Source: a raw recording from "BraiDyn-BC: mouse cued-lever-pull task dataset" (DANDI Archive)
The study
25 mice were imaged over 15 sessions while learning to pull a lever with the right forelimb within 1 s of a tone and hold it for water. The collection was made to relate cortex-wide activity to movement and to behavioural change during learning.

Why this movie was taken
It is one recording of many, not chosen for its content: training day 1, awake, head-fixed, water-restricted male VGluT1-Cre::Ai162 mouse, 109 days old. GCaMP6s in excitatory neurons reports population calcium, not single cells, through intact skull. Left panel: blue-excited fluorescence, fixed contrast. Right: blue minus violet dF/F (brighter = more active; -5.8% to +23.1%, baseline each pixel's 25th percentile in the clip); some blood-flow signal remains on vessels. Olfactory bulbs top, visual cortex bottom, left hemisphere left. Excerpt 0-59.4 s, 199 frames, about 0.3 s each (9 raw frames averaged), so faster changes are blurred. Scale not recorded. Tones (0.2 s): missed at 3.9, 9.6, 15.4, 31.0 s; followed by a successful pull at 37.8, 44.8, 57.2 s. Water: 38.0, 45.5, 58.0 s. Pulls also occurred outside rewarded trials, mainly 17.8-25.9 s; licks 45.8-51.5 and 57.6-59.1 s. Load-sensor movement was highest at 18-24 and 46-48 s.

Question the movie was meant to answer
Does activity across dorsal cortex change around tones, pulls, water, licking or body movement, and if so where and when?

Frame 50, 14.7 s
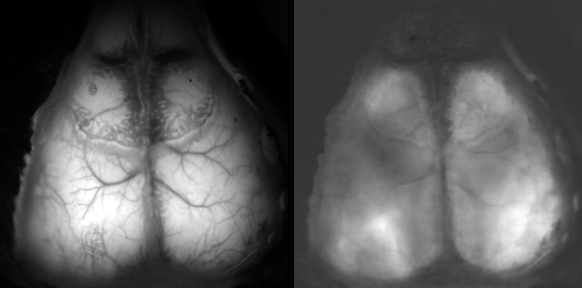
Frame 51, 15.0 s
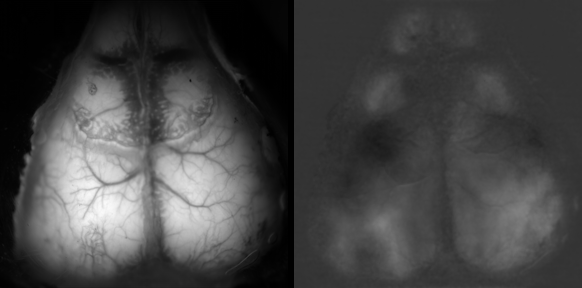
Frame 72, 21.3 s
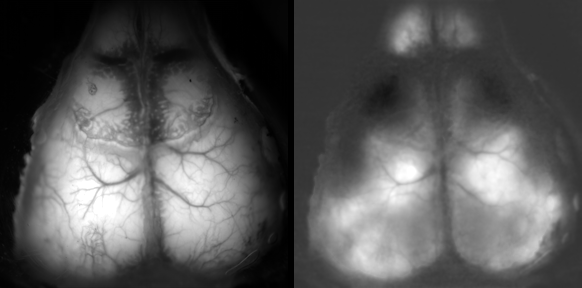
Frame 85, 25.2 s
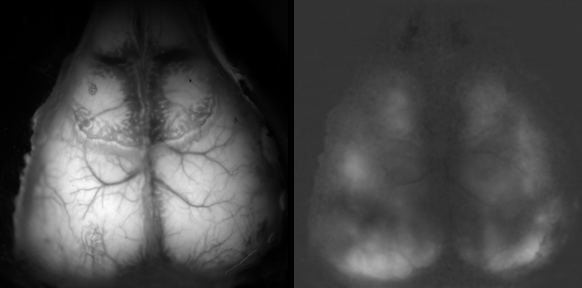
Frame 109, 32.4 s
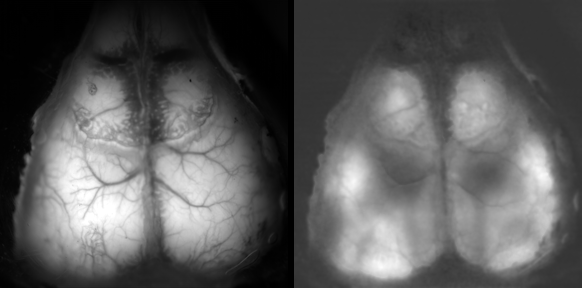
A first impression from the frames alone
The areas left out of several surges are the same areas that dominate during movement. Frames: at 8.4 and 32.4 s, frontal, lateral and posterior cortex is bright around paired dark islands in medial somatosensory cortex. At 18.6-21.9 s those islands are the brightest cortex while the anterolateral frontal areas are dark. The left island at 8.4 s has a small darker core near where a small bright core appears at 18.6-21.3 s. The exclusion is only partial at 14.7 and 34.5 s. Inference: limb-trunk cortex may be gated out of the internal rhythm, or two competing networks may share the cortex.

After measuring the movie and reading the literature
Movement-active cortex left out of one quiet surge
In one surge of cortical activity out of 13 while a mouse was fairly still, the two patches that light up most when it moves stayed dark in almost exactly the same place, but in most surges those patches joined in, usually more weakly than the rest.

The claim that several surges exclude the movement areas does not hold. One of 13 low-load surges in this clip is a clean, well-placed exclusion, and none of 48 in the same mouse's two other clips has both holes within 10 px of the movement foci.

That one event is real. During movement a pair of medial somatosensory-parietal patches becomes the most active cortex and follows the load sensor (r=0.79), while anterolateral frontal cortex does not (-0.27). At 8.4 s dark islands lie 2 px from those foci on both sides, overlap 81-91%, and the whole map is nearly inverse (r=-0.79). The small left core coincides to about 1 px. None of 400 random quiet-frame differences was within 3 px on both sides, though the frame was chosen by eye first. The focus rises 0.1% while its ring rises 4.5%, and blue light alone shows the deficit. Movement shifts the percentile baseline by only 0.47%. So display, baseline and blue-violet subtraction did not create it. Averaging nine frames could hide a delayed rise, and a one-minute excerpt cannot give its frequency.

At 32.4 s the match is loose (6-10 px), the focus joins at about 60% of the cortical rise, and the map is not inverse. Two other surges with little rise, frames 4 and 182, begin with the focus already raised. At 34.5 s it joins almost fully and at 14.7 s it exceeds the mean.

What is common is weaker participation: below the cortical mean in 12 of 13 surges, median ratio 0.65 (0.76 if delay is allowed). The same mouse gives 0.81 and 0.63, but there the weakness belongs to medial cortex generally. Two other mice agree, less clearly with a looser load limit; a third is opposite at 1.09.

Gating and competition are not supported. The focus does not dip at 8.4 s. In quiet frames it rises with frontal cortex (+0.45; differences +0.75), turning negative only after the global signal is removed. Inhibition, thalamic input and limb identity were not testable.

The best account is varied spontaneous patterns that favour frontal, lateral and posterior cortex, beside a body-somatosensory area driven mainly by movement. The nearest paper opened, PMC10592480, already reports strong hindpaw and minimal net anterolateral frontal activation in locomotion, with large frontal fluctuations at rest. The data-paper passages read do not make the comparison. What is left as new is one striking event.

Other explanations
1. Active gating of limb-trunk cortex, about 5%. For: frame 29 alone, rise near zero beside 4.5% in the ring. Against: 1 clean case of 13 and 0 of 48 in the same mouse's other clips; no dip; quiet derivative coupling +0.75 to +0.91. Not testable here: inhibition or thalamic input.
2. Two competing networks, about 7%. For: frontal area dark during movement; partial r -0.45, -0.17, -0.31; 5 of 20 rest surges with map r below -0.5. Against: raw quiet r 0.45, 0.75, 0.55; global regression favours negative values.
3. Delay rather than absence at frame 29: not excluded. The focus rises to 4.5% by frame 32, in the next surge, and the 0.3 s averaging hides order.
4. Percentile baseline, under 3%: increments keep the islands; shift 0.47%.
5. Blood-flow or subtraction, about 3%: deficit in blue only; violet alone was not available.
6. Local optical gain for the small core being both brightest and darkest: possible, not tested; cannot explain an island that fails to rise.

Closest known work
PMC10592480 (opened by keyword passages): wide-field imaging of awake Thy1-jRGECO1a mice. Same: strong hindpaw activation during locomotion with minimal net activation of anterior lateral frontal cortex; large bilateral frontal fluctuations at rest that fall in locomotion and are less synchronized with posterior cortex. Differs: wheel locomotion; the passages read do not describe movement areas as dark holes inside single rest surges. Left as new: one well-matched event, plus a weak average deficit not unique to the foci.
PMC9687960 (opened by keyword passages), review: locomotion raises somatosensory firing and changes connectivity. Movement half only. It cites Vanni 2017 and Mohajerani 2013 (modules and alternating motifs), not opened.
PMC6510533 and PMC5328594: search openings only, ongoing bilateral fluctuations and spontaneous motifs.

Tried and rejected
- Repeated co-located exclusion: rejected; 3 of 13 within 10 px, 1 within 3 px, 0 of 48 elsewhere in this mouse.
- My first count of three near-zero surges: narrowed to one, because frames 4 and 182 start from a raised focus.
- Strict reciprocity: rejected at 32.4 s and reversed at 14.7 s.
- Competition from quiet correlations: only after global regression.
- Baseline and subtraction artefacts: rejected as main cause.
- Foci as unique minima in the same mouse's other clips; universality across mice: not supported.
- The first overlap run stopped part-way with an error and was rerun.
Limits: load is a 2 s mean, so 'quiet' is approximate; nine frames are averaged; surges are not independent; 1 min excerpts; three clips come from one mouse; the 8.4 s frame was picked by eye before the chance test.

